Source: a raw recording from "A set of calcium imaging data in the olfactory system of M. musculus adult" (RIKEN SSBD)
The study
The authors use in vivo two-photon GCaMP imaging in adult mice to compare activity during nasal airflow (natural breathing, artificial sniffing or continuous flow) and during odors, in sensory neurons, their axon terminals in bulb glomeruli, and mitral/tufted cells.

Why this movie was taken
It is one trial of a series on mechanosensory (airflow) responses, filming olfactory sensory neuron cell bodies in the olfactory epithelium. GCaMP (variant not recorded) brightens when calcium rises. The site and the use of an odor (identity unknown) are inferred from a folder name. Artificial sniffing is inferred at one cycle per 0.6 s. Stimulus times are not recorded; odor onset at about 49 s is inferred from other trials of the series and is uncertain here. Both panels show the same 509 x 24 µm strip. Top: gray fluorescence. Bottom: dF/F against the 42-47 s mean (black no change; red, yellow, white increasing; blue, cyan decreasing), blurred by 3 µm. 282 frames, each the mean of 3 scans, 0.106 s apart, cover 30.0-59.8 s of a 60 s recording. No motion or bleaching correction; airflow may move the tissue.

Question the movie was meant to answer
Does calcium in individual sensory neurons change during artificial sniffing or the probable odor, and if so, when and in which cells?

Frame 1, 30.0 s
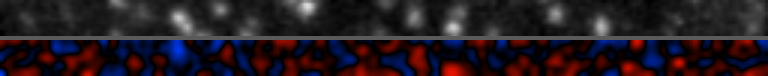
Olfactory sensory neurons are bipolar cells packed into the nasal epithelium. Each sends a dendrite bearing cilia to the mucus and an axon to a glomerulus in the bulb, and in mouse each typically expresses one odorant receptor. From other work, receptor activation works through Golf and adenylyl cyclase III to raise cAMP, opening cation channels that admit calcium; chloride efflux adds depolarization, and spiking brings more calcium into the soma. Some of these neurons also respond to mechanical force through the same cAMP cascade, so airflow alone might excite them. The trial asks which somata respond to sniffed air, to the probable odor, or to both.

At this moment the population shows no coordinated response. About ten neurons stand out from dim neighbours, which probably reflects differences in GCaMP level, resting calcium and focal depth rather than activity. Relative to the later reference period, small increases and decreases are intermingled across cells and the dim tissue between them, as expected from noise around a resting level. One bright soma reads modestly above reference and another below; spontaneous firing could do this, but so could slight tissue displacement, and one frame cannot separate them. Whether sniffing is already under way is unknown.

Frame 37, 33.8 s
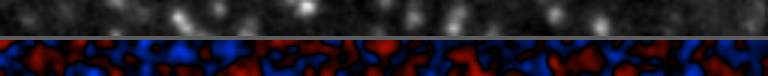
The sensory neurons stay at rest through these four seconds: no soma shows a sustained calcium rise, and no group of cells brightens and stays bright. The same neurons keep nearly the same brightness, supporting the view that their differences reflect GCaMP level, resting calcium or depth rather than ongoing responses.

A faint rhythm does run through the strip. Fluorescence swings about 5% either way every 0.60 s, the presumed sniff period. In two other trials of this field it keeps the same phase relative to the start of recording, which the animal's own breathing would not do, so artificial sniffing is probably already under way. The dim tissue between cells swings with the somata, and a few cells swing in the opposite direction; this fits airflow moving the tissue slightly through focus better than calcium entry. The bright soma that read above reference at the start only follows this rhythm.

The upper part of the elongated bright profile, perhaps one of two touching somata, stays about 7% below its 42-47 s level while the lower part does not. Its resting calcium may be lower now than later, or slow drift may have changed its focus. In other work sensory neurons can follow the sniff rhythm without odor (PMC7378796). Here airflow evokes no sustained response, and a sniff-locked calcium change of a few percent would be hidden by the tissue rhythm.

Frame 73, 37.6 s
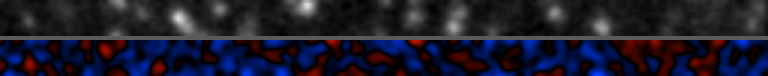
The sensory neurons remain at rest while the presumed sniffing continues: the 0.60 s rhythm keeps its size and phase, and no soma develops a sustained calcium rise. The decreases that look widespread in some frames from about 35.7 s are the low phase of this rhythm; averaged over whole cycles, cells and dim tissue stay near reference. The bright soma's dip near 36.4 s belongs to the same cycle, so neither its dips nor its earlier excess is evidence of spiking.

The upper part of the elongated profile departs from this pattern. It lies about 10% below its 42-47 s level until nearly 36 s, then comes to about 5% below by 37.6 s, while its lower part stays at reference. In two other trials of this field the same soma again reads low at this stage, by about 20%, without matching changes in its neighbours. A slow rise in that neuron's resting calcium is therefore plausible, although a very local change in focus could look alike.

Airflow still evokes no sustained response, and the rhythm is shared too widely to be assigned to calcium in individual neurons.

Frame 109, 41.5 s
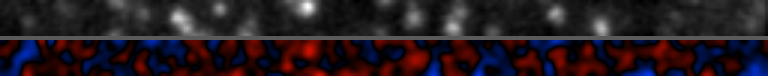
The sensory neurons still show no coordinated calcium response, but one of them departs from rest. The upper part of the elongated profile falls further, to about 15% below its 42-47 s level from 39.5 to 41.0 s, then returns most of the way within about 0.2 s. The lower part, only about 10 µm away, changes by a few percent.

The loss has the rounded shape of the upper soma, with no brightening along one edge as sideways movement would give. A transient drop in that neuron's resting calcium is therefore at least as likely as displacement; a very local shift in focus remains possible, especially as the return is so quick for calcium recovery. The dip also shows that the approach to reference seen by 37.6 s was not a steady recovery.

The brightest soma's move from slightly below to modestly above reference, and the slight increases in dim tissue and other cells in some frames, follow the 0.60 s tissue rhythm and average out over whole cycles. Presumed sniffing thus still drives no sustained response.

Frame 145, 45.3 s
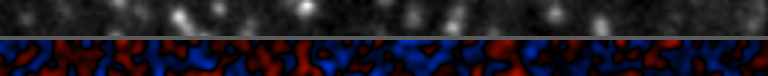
The sensory neurons stay at rest, with no soma holding a calcium rise and no group of cells brightening together beyond the 0.60 s rhythm that has run since the start. The upper part of the elongated profile reads low again for a moment at 42.1 s and averages about 9% below reference through 43 s, then settles at or slightly above it from about 43.4 s. The lower part stays at reference throughout.

The profile's outline flickers from frame to frame, but it is no consistently narrower when the soma is dim than when it is bright. Shape therefore gives no good evidence for sideways displacement; a slow rise in this one neuron's calcium or a very local change of focus both remain possible.

The brief rises and falls of the brightest soma and of another soma at 42.1 s match the rhythm, which the dim tissue shares. From 42 s the cells are being compared with a mean that includes these moments, so closeness to reference is partly built in. The stable cycle-averaged fluorescence nevertheless makes this a reasonable resting baseline, recorded while presumed sniffing continues.

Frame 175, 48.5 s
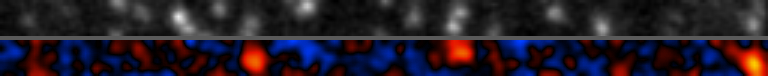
Three sensory neurons now begin a calcium rise, the first clear response of the trial. Each was near reference at 47.9 s, shows a first slight increase at about 48.4 s and is well above reference by 48.5 s: a dim soma between two of the brightest cells, the upper of two closely apposed somata, and, most strongly, a dim soma at the far end of the strip. They lie roughly 140-190 µm apart, while most neurons between them stay near reference. A focus shift would not be expected to brighten only these cells so sharply, so a shared stimulus is likelier.

The probable odor fits best, presumably opening cAMP-gated channels in neurons whose receptors bind it, which would explain the sparse, scattered pattern. In two other trials of this field the same three neurons begin to rise at the same time within about 0.1 s, so the onset is set by the protocol and not by spontaneous spiking. It slightly precedes the 49 s inferred for the series.

The start of sniffing is an unlikely cause, because the 0.60 s tissue rhythm has been running unchanged since 30 s. A change in airflow accompanying the odor cannot be excluded. Whether the rises persist is not yet known.

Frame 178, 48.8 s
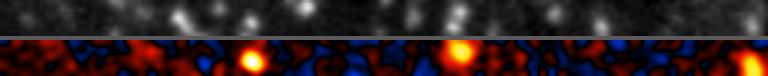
The three responding sensory neurons keep accumulating calcium, so the onset seen at 48.5 s was the start of a real response and not a one-frame flicker. Their time courses differ. The soma between the two brightest cells climbs fastest, overtaking the far-end soma by 48.7 s and emerging as a distinct round cell in the raw fluorescence. The upper soma of the apposed pair rises steadily, without a plateau. The far-end soma, which led at first, gains only modestly.

Calcium entry through transduction and spiking probably still outpaces its removal, with GCaMP's own kinetics slowing the apparent rise. Different receptor affinities or odor arrival times could explain the unequal slopes, but a dim resting soma also gives a larger fractional change.

A weaker cell may be joining: a dim soma between the elongated profile and the near end of the strip, opposite the far-end responder, creeps above reference from about 48.7 s. Other neurons show no comparable rise. The shift of dim tissue from slight decreases to slight increases is the upswing of the 0.60 s tissue rhythm, so half a cycle gives no evidence for calcium locked to the sniff.

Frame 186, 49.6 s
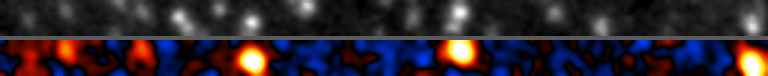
The odor-like response deepens and recruits more neurons. All three early responders keep gaining calcium. The soma between the two brightest cells rises fastest until about 49.4 s; its slight sag by 49.6 s falls on the low phase of the 0.60 s tissue rhythm, so it cannot be read as removal catching up with entry. The upper soma of the apposed pair and the far-end soma are still climbing.

A fourth, dim soma near the opposite end of the strip starts to rise at about 49.0 s and is clearly up by 49.2 s, weaker than the others. Its delay of about 0.6 s equals one sniff cycle, so it may have needed a second sniff, or it may be less sensitive to the odor. The fifth, between it and the elongated profile, has been rising weakly since about 48.7 s and is strongest at 49.6 s. Unequal latencies are expected if the cells carry different receptors, as other work finds across sensory neurons (PMC9354957). In two other trials of this field the same two weak cells rise, which makes both likely responders.

The pair's lower soma shows no comparable rise, and dim tissue elsewhere only follows the rhythm, so selective receptor activation remains likelier than a shared focus shift.

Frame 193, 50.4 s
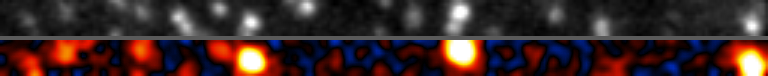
The three early responders hold calcium high through more than one sniff cycle and still gain, so the response is sustained and entry still exceeds removal. The far-end soma, slowest from the start, climbs most over this interval, by about a third. The upper soma of the apposed pair also gains, and the soma between the two brightest cells approaches a plateau from about 49.8 s. GCaMP decay is too slow to show clear dips between sniffs; the ripple that remains is mainly the tissue rhythm.

The weaker fourth soma stays up. The fifth remains above reference throughout and keeps gaining slowly. A very dim soma nearer the end of the strip is also modestly raised. Between the elongated profile and the fastest responder, another soma stays above reference from about 49.8 s and is strongest at 50.4 s, a late and weak rise. In two other trials of this field it also rises late, so it is a likely responder.

The dim tissue around the weak cells near that end brightens too, and does so in those trials, so out-of-focus responding neurons are likelier than chance displacement. Most neurons farther along stay near reference, which still favours selective odor activation.

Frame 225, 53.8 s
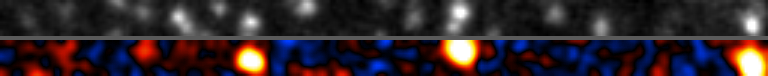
The three strong responders reach their peak at about 51-52 s and then begin to decline together, to roughly 80% of peak by 53.8 s, more than five seconds after onset. Calcium removal, with GCaMP unbinding, now slightly exceeds entry in all of them. The far-end soma is the last to turn and loses least.

The weaker cells peak near 51 s and mostly fade faster. The fourth soma is down to about half its peak by 53.8 s but still clearly above reference. The fifth keeps about two-thirds. The soma beside the fastest responder rises to about a third above rest near 51 s and holds for some three seconds before falling to about half of that, a weak response and not a flicker. The lower part of the elongated profile also rises slowly by about 20% while the upper part does not, which again suggests two touching neurons. It does the same in two other trials of this field.

Adaptation, in which calcium-calmodulin reduces channel sensitivity to cAMP (PMC7198493), or falling odor could produce the decline, showing first in weakly driven cells. The brightest soma's dip at 52.1 s is the tissue rhythm, giving no evidence of suppression. That rhythm is no larger than before the response, so calcium pulsing with each sniff is not evident.

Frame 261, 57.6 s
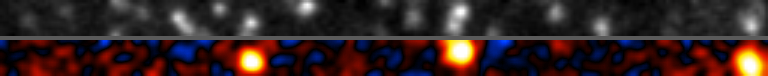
The strongly driven sensory neurons continue their recovery, with calcium removal overtaking entry, though all three remain well above rest. The soma between the two brightest cells and the upper soma of the apposed pair fall fastest, to about half their peak by 57.6 s. The far-end soma keeps more, about 60%; its weaker look in single frames, including 57.6 s, is partly the tissue rhythm, which runs in reverse in this cell.

The weaker cells have not all returned. The fourth and fifth hold small elevations, roughly a quarter to a third of their peaks, when averaged over whole cycles. The soma beside the fastest responder is back at reference by about 56 s.

Falling odor or adaptation of the cAMP cascade could reduce calcium entry, leaving membrane exchangers, pumps and internal stores to clear it; GCaMP unbinding adds lag. Most other neurons stay near reference, so a general focus shift is unlikely. The decline is gradual in all three strong cells, with no sharp turn that would mark the odor's end. Without a recorded odor offset, adaptation and stimulus end cannot be separated.

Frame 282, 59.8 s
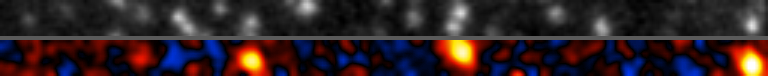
The three strongly driven sensory neurons continue to recover slowly, and the recording ends with calcium still well above rest in all three. The soma between the two brightest cells and the upper soma of the apposed pair end at a little over 40% of their peaks, their saturated cores essentially gone. The far-end soma keeps about half and a saturated core. Its brighter look at 58.0 s and weakening afterward are mostly the tissue rhythm on a steady decline.

Lingering odor, continued cAMP signalling or slow calcium clearance could each sustain this tail. The fourth and fifth responders keep about a quarter of their peaks, close to the frame-to-frame noise. The upper part of the elongated profile falls to about 13% below reference while its lower part does not, repeating its earlier one-cell dip, from lower resting calcium or a very local focus change.

Overall, three neurons respond strongly from about 48.4 s and a few weakly, while most do not, fitting selective odor activation. The 0.60 s rhythm has run unchanged since 30 s, so sniffing was probably under way throughout and airflow alone evoked no sustained response. The rhythm is shared with dim tissue, so it reports mainly movement; sniff-locked calcium changes of a few percent in single cells would remain hidden.

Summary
Olfactory sensory neurons detect odor with receptors on their cilia. From other work, receptor activation raises cAMP and opens cation channels, and the resulting depolarization and spiking bring calcium into the soma, where GCaMP reports it. From 30 to about 48 s the population stays near rest. A 0.60 s rhythm of about 5% runs through cells and dim tissue alike for the whole recording, in step with the protocol, so artificial sniffing is probably under way throughout and moves the tissue slightly through focus. One soma, the upper part of the elongated profile, dips by about 15% at 39.5-41.0 s, from lower resting calcium or a very local focus change.

At about 48.4 s three scattered somata start to rise together: one between two of the brightest cells, the upper soma of an apposed pair, and one at the far end. They peak at about 51-52 s. A few dim or weakly driven somata near the opposite end rise later, between about 48.7 and 49.8 s, peak near 51 s and mostly fade sooner. The strong responders decline together but keep about 40-50% of their peak at 59.8 s, when the recording ends. Most neurons never respond, as expected if the odor activates only certain receptors.

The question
The movie answers this partly. For the probable odor, calcium clearly rises in three individual neurons: compare 41.5 s with 48.8 and 50.4 s, and see its persistence at 59.8 s. Three or four weaker responders are likely. In two other trials of the same field the same strong and weak neurons rise at nearly the same times, which argues against spontaneous activity or a chance focus shift. Attribution to odor remains an inference, because stimulus times are unrecorded, but the unchanged rhythm makes the start of sniffing an unlikely cause.

For airflow, no sustained response appears during some 18 s of probable sniffing before 48.4 s. The rhythm at the sniff period is shared by dim tissue and reversed in some cells, so it is mainly movement. A sniff-locked calcium change of more than about 5% beyond it would probably have been seen in most cells; smaller ones, or ones in step with the movement, cannot be excluded.

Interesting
1. In the apposed pair, the upper soma responds strongly while the lower shows no comparable rise (48.8-50.4 s). Touching neurons may express different receptors. I am confident of the difference, less so of its cause; odor panels with receptor labelling of the same cells would test it.

2. Responders differ in latency. The fourth neuron starts about 0.6 s after the strong ones, one sniff cycle, while the fifth lags less and the soma beside the fastest responder lags more than a second. Lower odor sensitivity or a need for further sniffs could explain this. Confidence in the cause is low; trials across concentrations, with recorded sniff and odor times, would help.

3. The strong responders are dim at rest, whereas the brightest somata do not respond. Bright cells may have high resting calcium or GCaMP levels, or lack a suitable receptor. Dim baselines also inflate dF/F, although the responders brighten in raw fluorescence too. With so few cells this may be chance; a calcium-insensitive co-label and a strong general activator such as forskolin would separate these possibilities.

